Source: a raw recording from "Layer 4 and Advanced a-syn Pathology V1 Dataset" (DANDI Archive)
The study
Alpha-synuclein preformed fibrils, which seed Lewy-like aggregates, were injected into mouse primary visual cortex (V1), and neuronal calcium was later imaged there in vivo: layer 4 at 3-6 months, and Thy1-jRGECO1a mice at an advanced stage (11-13 months).

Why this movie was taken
It is one of many runs collected to follow V1 activity at the advanced stage; it was not chosen for what it shows and may be uneventful. Live mouse 1258, 12 months after injection; the file does not say whether it got fibrils or was a control. Spontaneous run, no stimulus stated. Two-photon imaging of jRGECO1a, a red calcium indicator in excitatory neurons that brightens when they fire and does not label aggregates. Left: fluorescence, fixed contrast. Right: same field, dF/F above each pixel's 30th percentile in this clip, 0% (black) to +30% (white); fine speckle is noise, embossed edges are tissue motion. Imaged at 10 Hz, 4 raw frames averaged: 150 frames, 0.4 s apart, 0-59.6 s, an excerpt (raw frames 190-789 of 3000). Rigidly aligned, smoothed in time and space; bleaching uncorrected. Brief events are blurred. Scale and depth not recorded; picture may be rotated or mirrored.

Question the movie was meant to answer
Does fluorescence change during this spontaneous run, and if so where, when, and in single spots or across the field?

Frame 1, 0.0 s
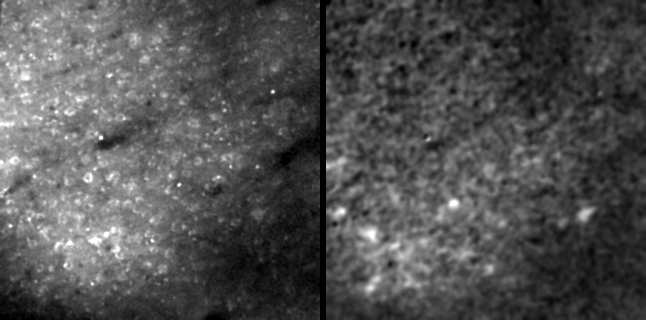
This is the visual cortex of a living mouse, where excitatory neurons carry jRGECO1a amid a dense neuropil of dendrites and axons. Many somata appear as rings because the indicator fills the cytoplasm and is largely kept out of the nucleus; blood vessels, which lack it, probably form the dark elongated gaps. When a neuron spikes, calcium enters through voltage-gated channels and binds the indicator, which brightens quickly and dims over hundreds of milliseconds as calcium is pumped out. With no stated stimulus, firing should reflect recurrent, thalamic and arousal-related drive. In other work, alpha-synuclein aggregates disturb synapses and excitability, but this animal's treatment is unknown and aggregates are not labelled. The small, very bright puncta could be indicator accumulated in lysosomes or lipofuscin in an aged brain, so they are not evidence of pathology.

At this moment the network is sparsely active. A few separate soma-sized spots stand near the top of the dF/F range, one compact and round, probably single neurons with raised calcium after recent spikes. Around the densest group of bright cells, the neuropil is also mildly elevated, suggesting local shared input, while most other tissue stays near baseline. The paired dark-bright edge beside a vessel is tissue displacement. One frame cannot show whether these signals are rising or decaying.

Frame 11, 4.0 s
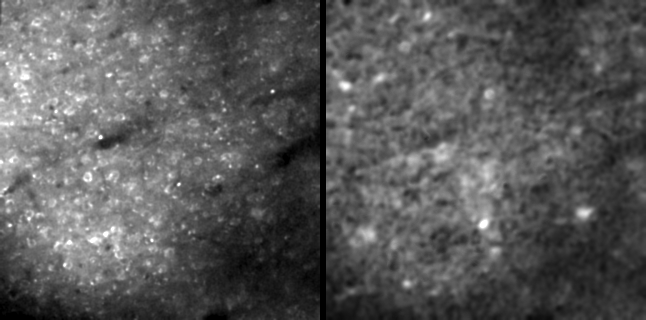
Individual neurons take turns firing, so the spots in the first frame were moments in separate, short calcium transients. The compact round cell is still bright at 0.8 s, fades by 1.2 s and is gone by 2.0 s. Two neighbouring somata rise from about 0.8 s to a joint peak near 2.0-2.4 s. One drops first, while the other, its cytoplasmic ring visibly brighter in raw fluorescence, stays high to 2.8 s and is nearly at baseline by 4.0 s. A third cell, far away on the brighter side, is strong at 2.4-3.2 s. Their overlap could reflect shared input or chance. A rise spread over a second or so suggests several spikes summing, followed by calcium extrusion and indicator unbinding.

One cell at the dimmer side stays elevated throughout, perhaps through repeated firing, though a slow focus shift could also do this. The neuropil glow around the dense group fades and is gone by 1.2 s. The background of the whole field then swells by almost two percentage points of dF/F at 2.4 s and again at 4.0 s, probably shared neuropil drive, though small movements could contribute. At 4.0 s a new soma lights up beside a diffuse neuropil patch, probably local synaptic drive.

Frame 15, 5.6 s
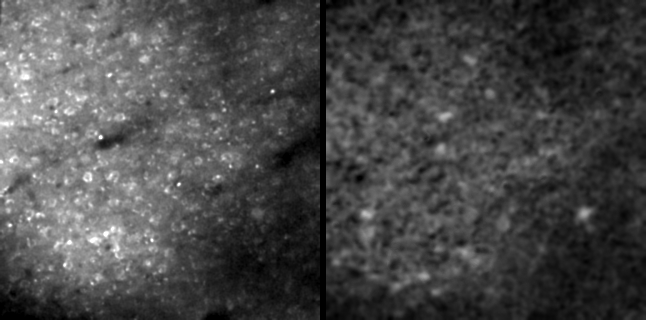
The network keeps handing activity from cell to cell, while its shared background falls. The soma beside the diffuse neuropil patch stays bright to 4.4 s, then is nearly gone by 4.8 s. The patch fades with it, which fits a brief local burst of input but does not show that the input drove the cell. Two separated somata in the upper half begin rising at 4.8 s, peak together at 5.2 s and are dimming at 5.6 s; shared input or chance could explain this. Another cell brightens toward the lower left at 5.6 s.

Between 5.2 and 5.6 s, dF/F drops across most of the field, most clearly at the top, while individual somata remain visible. Neuropil could be losing a common drive, such as an arousal-related one, as calcium clears. A small axial brain shift could also do this, and these frames cannot separate the two. The persistently elevated cell on the dimmer side stays bright, favouring a source local to that cell.

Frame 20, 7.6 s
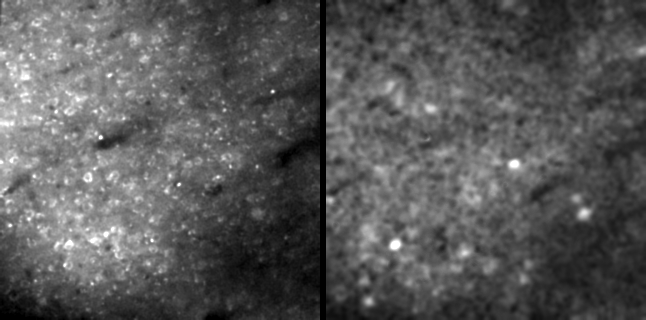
The network is recovering from its quiet spell, and single neurons fire before the wider rise. Background dF/F bottoms out near 6.0-6.4 s, then climbs across most of the field to 7.6 s. Already at 6.0 s a soma in the lower part begins to brighten; it peaks around 6.4-6.8 s and has nearly decayed by 7.6 s. Near the dense group, two adjacent somata are lit together at 6.8 s, but one fades while the other becomes very bright, so close neighbours follow separate spike histories. In mid-field, one soma peaks at 6.8 s and an adjacent one takes over by 7.6 s, perhaps through shared local input.

The broad rise could be neuropil calcium from returning synaptic or arousal-related drive. However, vessel gaps on the dimmer side darken at the same time, so axial tissue movement, or vessel dilation, may contribute. The long-elevated cell stays bright throughout, unlike these brief transients.

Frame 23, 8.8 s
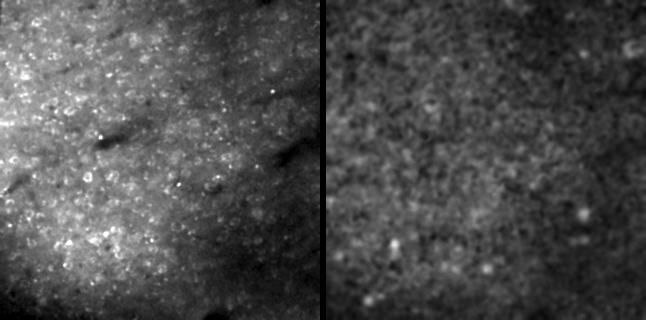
The broad rise was temporary: background dF/F holds to about 8.0 s, then falls across most of the field by 8.8 s, making a swell of roughly two seconds. Neuropil calcium could be clearing as shared synaptic or arousal-related drive wanes. However, the vessel gap on the dimmer side, which darkened during the rise, also returns toward its surroundings, so axial movement or a vessel change remains a serious alternative.

Single neurons keep their own timing. One soma in the upper half peaks at 8.0 s and nearly disappears by 8.8 s. In mid-field, the bright soma is joined by its neighbour at 8.0 s, which outlasts it at 8.4 s before both fade. The strong cell in the dense group stays bright to 8.4 s, probably sustained by several spikes, then drops. As these decay, a ring-shaped signal appears near the upper edge on the dimmer side, probably cytoplasmic calcium in another soma. The long-elevated cell finally weakens but remains above its surroundings.

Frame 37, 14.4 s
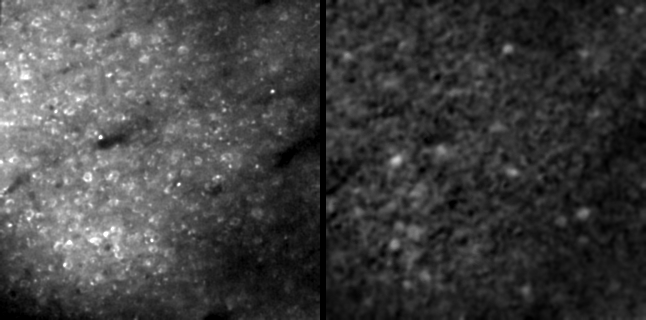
The network keeps passing activity between neurons, and some cells now fire again, so part of the sparse activity is recurrent. One soma in the upper corner on the brighter side is strongly lit from 9.6 s, decays by 11.6 s and fires again at 13.6 s. Another, in the upper half, is bright at 12.4 s, absent at 13.6 s and back at 14.4 s. In the dense group, one cell builds from 8.8 s to a strong signal at 10.8-11.6 s, visible in raw fluorescence, then is nearly gone by 12.4 s, probably a sustained spike train ending. At that moment two neighbours at the edge of the tissue are bright together, perhaps through shared input.

Background dF/F swells at 9.6-10.0 s, falls to about half by 11.6 s, then rises around 13.2 s mainly in the upper tissue, while the dense group hardly takes part. The shared signal can therefore be regional, and neither swell brings general somatic firing. A vessel gap stands out darker each time; lacking indicator, it would do so if the neuropil brightened around it, though motion remains possible. The long-elevated cell dims around 11.6-12.4 s and recovers, which favours repeated firing over slow focus drift.

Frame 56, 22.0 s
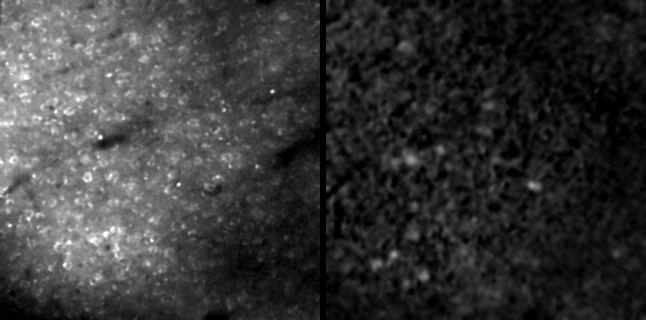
The network stays sparsely active, and neurons around one vessel gap are repeatedly recruited. Two adjacent somata there mostly trade dominance: one leads at 14.4, 18.4 and 20.8 s, the other at 16.8 and 22.0 s. Near 17.2 s they are about equally active, so neither excludes the other. At 20.8 s several spots line up along the gap, perhaps co-active cells, though a motion edge could contribute. Farther along the brighter side, three neighbours light together at 19.6 s and do not stand out at 18.4 or 20.8 s; shared local input is plausible, but chance is possible.

Elsewhere, one mid-field soma dominates at 15.6 s, two distant cells are strong at 18.4 s, and one below the dense group is bright at 20.8 s and mostly decayed by 22.0 s, as expected when calcium clears after a brief burst.

Background dF/F swells twice, around 18.0 s mostly in the upper tissue and around 20.4 s mostly near the dense group, and is low again by 22.0 s. Regional neuropil drive fits this, though axial motion is not excluded. The long-elevated cell no longer stands out from 15.6 s, so its activity was a prolonged episode, not a permanent state.

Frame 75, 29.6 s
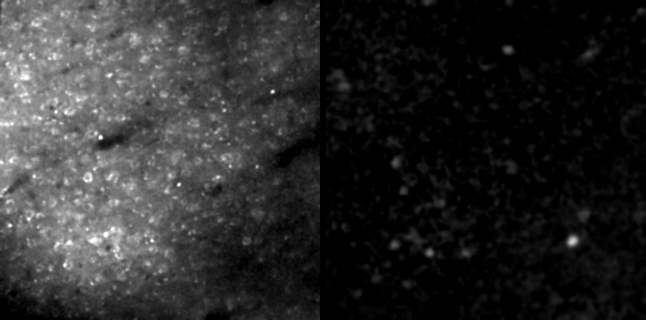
Firing by single neurons and the shared background now clearly come apart. At 23.2 s a few somata in and above the dense group are strong while the surrounding neuropil is low; at 24.4 s the reverse holds, with a diffuse rise centred mid-field and only weak somata. Neuropil signal pools many dendrites and axons, so subthreshold or distant input could raise it without making local cells fire, though axial motion could also contribute.

One soma below the central vessel gap, lit at 22.0 s, fires again at 27.2 s. A diffuse mid-field patch brightens at 27.2 s, and a soma beside it stands out at 28.4 s, perhaps through shared local input.

By 29.6 s the background is very low across the field. Yet a cell on the dimmer side, faintly raised at 28.4 s, is now the strongest, with its cytoplasmic ring visible in raw fluorescence. This is probably calcium summed over a spike burst; a field-wide focus shift alone would not readily explain it.

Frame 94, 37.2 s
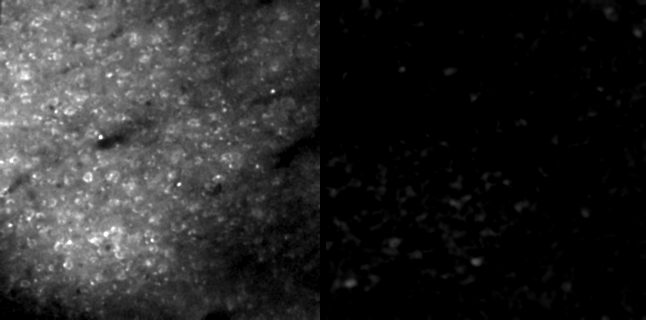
The network passes through its most synchronous event so far, while the shared signal collapses. The strong dimmer-side cell is back near baseline by 30.8 s. By then a mid-field soma and one in the dense group have fired, and both are gone by 32.0 s. The long-elevated cell also rises again, near 30.0 s.

From 31.2 s the upper, brighter tissue brightens, and about three dozen soma-sized spots, nearly half of them there, rise together to a peak at 32.8-33.2 s. Most had shown no comparable rise before. Cytoplasmic rings brighten in place, and there many more cells gain signal than lose it; a focus shift should do both, and changes somata relatively little (PMC7318612). Coordinated firing is therefore the likelier reading, though some movement accompanies it.

Meanwhile raw fluorescence falls about 8% within 0.8 s of 31.6 s and bottoms near 34.0 s, about 12% down and more on the dimmer side, before largely recovering by 36.0 s. Stable puncta dim only about 5%, so the loss lies mostly in diffuse neuropil and out-of-focus signal. Part is probably optical or due to movement, so it is not proof of network silencing.

One upper soma stays lit from 33.6 to 34.8 s, joined by its neighbour. The long-elevated cell returns from 35.2 s, and by 37.2 s only weak activity remains.

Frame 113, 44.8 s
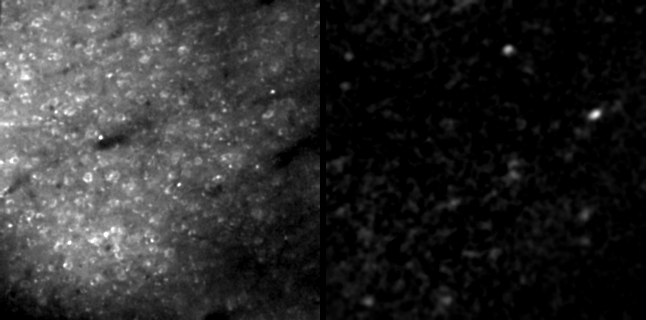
The network regains its shared background unevenly, then returns to isolated single-cell firing. At 38.4 s the neuropil is still almost dark, yet two somata on the dimmer side signal. A diffuse mid-field patch appears at 39.6 s and weakens by 40.8 s, then a wider rise fills most of the field at 42.4-43.2 s while the upper, brighter corner stays low. That reverses the regional bias at 32.0 s. Regional synaptic drive could do this, and the somata and puncta keep their places and sharpness, but a slight tilt of the cortex is not excluded.

Of the first two somata, one is quiet at 39.6 s and active again at 40.8 s with an adjacent cell, possibly through shared input. The other sits where the long-elevated cell was, and stays raised through 44.8 s at roughly half its early strength. That cell is therefore intermittently active, probably through repeated firing, rather than finished after one episode. Several mid-field and dense-group somata take turns at 42.4-43.6 s. As the background falls at 44.8 s, two distant neurons flare, one with a clearer cytoplasmic ring in raw fluorescence, probably recent spike bursts rather than a field-wide shift.

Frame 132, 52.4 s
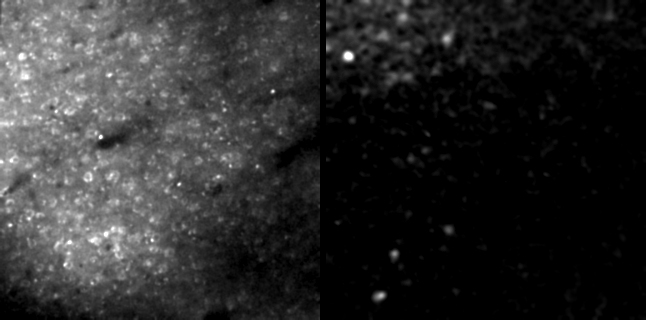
The network first fires through brief single-cell bursts, then its shared signal becomes regional again. At 45.6 s two upper neurons are bright together beside a mild local swell. At 46.4-47.2 s two neurons beside the dense group reach the top of the dF/F range and rise by about half their resting fluorescence, while the neuropil immediately around them glows and the rest of the field stays low. Both are down to about half by 47.6 s and are no longer prominent at 48.8 s. Each probably fired a short, strong spike train, with local shared input the likely link. By 48.8 s a mid-field soma and a few others have taken over.

Background dF/F rises across most of the field at 50.0 s and then falls, but the upper third swells again to 52.0 s. This resembles the regional bias at 32.0 s only loosely, because different cells take part and there is no comparable collapse elsewhere. Regional synaptic drive or a slight tilt could explain it.

One upper-corner soma, active at 45.2-46.0 s and quiet at 47.2-48.8 s, fires from 50.0 s with peaks at 50.4 and 52.0-52.4 s. One of the 47.2 s pair also reappears weakly, so individual firing continues where the background is low.

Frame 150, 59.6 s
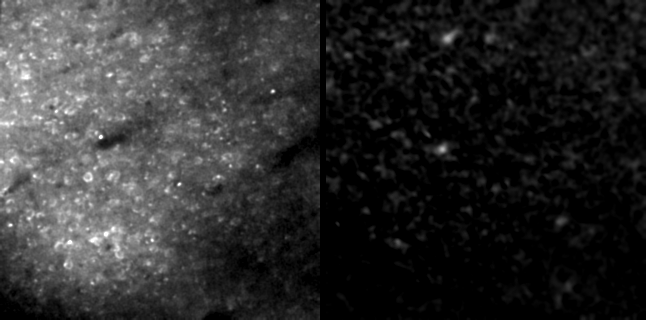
The network ends the clip in a quiet spell, with only a few neurons firing. The upper swell collapses with the rest of the background by 52.8 s. The strongly lit upper-corner soma has nearly decayed by 53.6 s, when another upper neuron peaks and the background rises again across the upper third. By 54.8 s it is patchy and mostly on the brighter side, as shifting regional drive or a relaxing tissue tilt would produce.

At 54.8 s a dense-group neuron fires strongly, its soma visibly brighter in raw fluorescence; it is weaker at 56.0 s and gone by 57.2 s, consistent with calcium clearance after a spike train. Background then sinks field-wide to 58.4 s. Bleaching explains little of this late low, because mean raw fluorescence has hardly declined over the last fifteen seconds; the drop is a renewed dip of the shared signal. The upper-corner cell still reappears, and a lower neuron lights up.

At 59.6 s faint background returns and two somata, previously raised at 52.4 and 54.8 s, stand out again, probably from renewed firing. Across the clip, the clearest activity is in single neurons, while field-wide changes remain partly confounded by motion.

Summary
Excitatory neurons in this mouse's visual cortex report spiking through jRGECO1a: calcium enters, the indicator brightens, then dims as calcium is cleared. For most of the 59.6 s the network was sparsely active, with a few somata lit at a time and most transients lasting about one to three seconds. Different neurons took turns, and some fired repeatedly, such as an upper-corner cell at 9.6, 13.6, 45.6 and 50.0-52.4 s. One dimmer-side cell stayed raised from the start until about 15 s, rose briefly near 30.0 s, and was raised again, more weakly, at about 35-46 s.

The exception came at 31.6-33.6 s, when about three dozen soma-sized spots, nearly half of them in the upper, brighter tissue, brightened together while the shared background collapsed. Raw fluorescence reached its lowest near 34.0 s, about 12% below its level just before, and largely recovered by 36.0 s.

The shared background, probably mostly neuropil, also swelled at 2.4, 4.0, 7.6, 9.6-10.0, 13.2, 18.0, 20.4, 24.4, 42.4-43.2 and 50.0-52.0 s, sometimes in only part of the tissue. In other work, V1 neuropil fluctuations are far more coherent across space than cell firing (PMC5519560). Beneath these swells, mean fluorescence fell about 9% over the first 30 s and was nearly level from about 42 s, so the early clip looks bright and the late clip dark.

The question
The movie answers it, except for the cause of the broad changes. Fluorescence clearly changes in single soma-sized spots throughout, without one fixed site. The best examples are 7.6, 29.6, 47.2 and 54.8 s, when some cytoplasmic rings also brighten in raw fluorescence. Many cells also change together once, at 31.6-33.6 s, mostly in the upper, brighter tissue rather than evenly across the field. Field-wide change is visible too: compare 7.6 s with the near-black 34.0 s. Bright stable puncta stay within a few percent during the ordinary swells and dim only about 5% at 34.0 s. The broad changes therefore lie mostly in diffuse neuropil and out-of-focus signal, but axial motion, vessel changes and slow bleaching could still contribute. One animal of unknown treatment says nothing about alpha-synuclein.

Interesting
1. About three dozen somata brightened together at 31.6-33.6 s as the background fell; most showed no other clear transient. Rings brightened in place, and in the upper tissue four times as many cells gained as lost signal, unlike a movement episode in another recording of this mouse. This suggests a coordinated burst, perhaps with movement or arousal. Confidence is moderate. Raised spontaneous activity and synchrony occur in fibril-seeded somatosensory cortex (PMC8643497), but this mouse's treatment is unknown. Test with the full 3000-frame run, a calcium-insensitive second fluorophore, and pupil and running records.

2. One neuron stayed raised for about 15 s among brief transients, fell silent, then returned near 30.0 s and at about 35-46 s. Repeated firing is likelier than slow calcium clearance or focus drift, but it lies in dim tissue where small shifts matter. Confidence is moderate. Test with deconvolution and targeted recording.

3. Neighbours beside a vessel gap seemed to alternate (14.4-22.0 s), but they overlapped near 17.2 s and their traces were uncorrelated, within what chance allows. Somatic and background signals came apart (23.2 versus 24.4 s), which could reflect distant or subthreshold input. The regional swells at 13.2, 31.6 and 52.0 s did not all recruit the same cells. I am fairly sure of these patterns, not of the drive behind them. Test by segmenting cells, subtracting neuropil, comparing with time-shifted traces, and volumetric imaging.

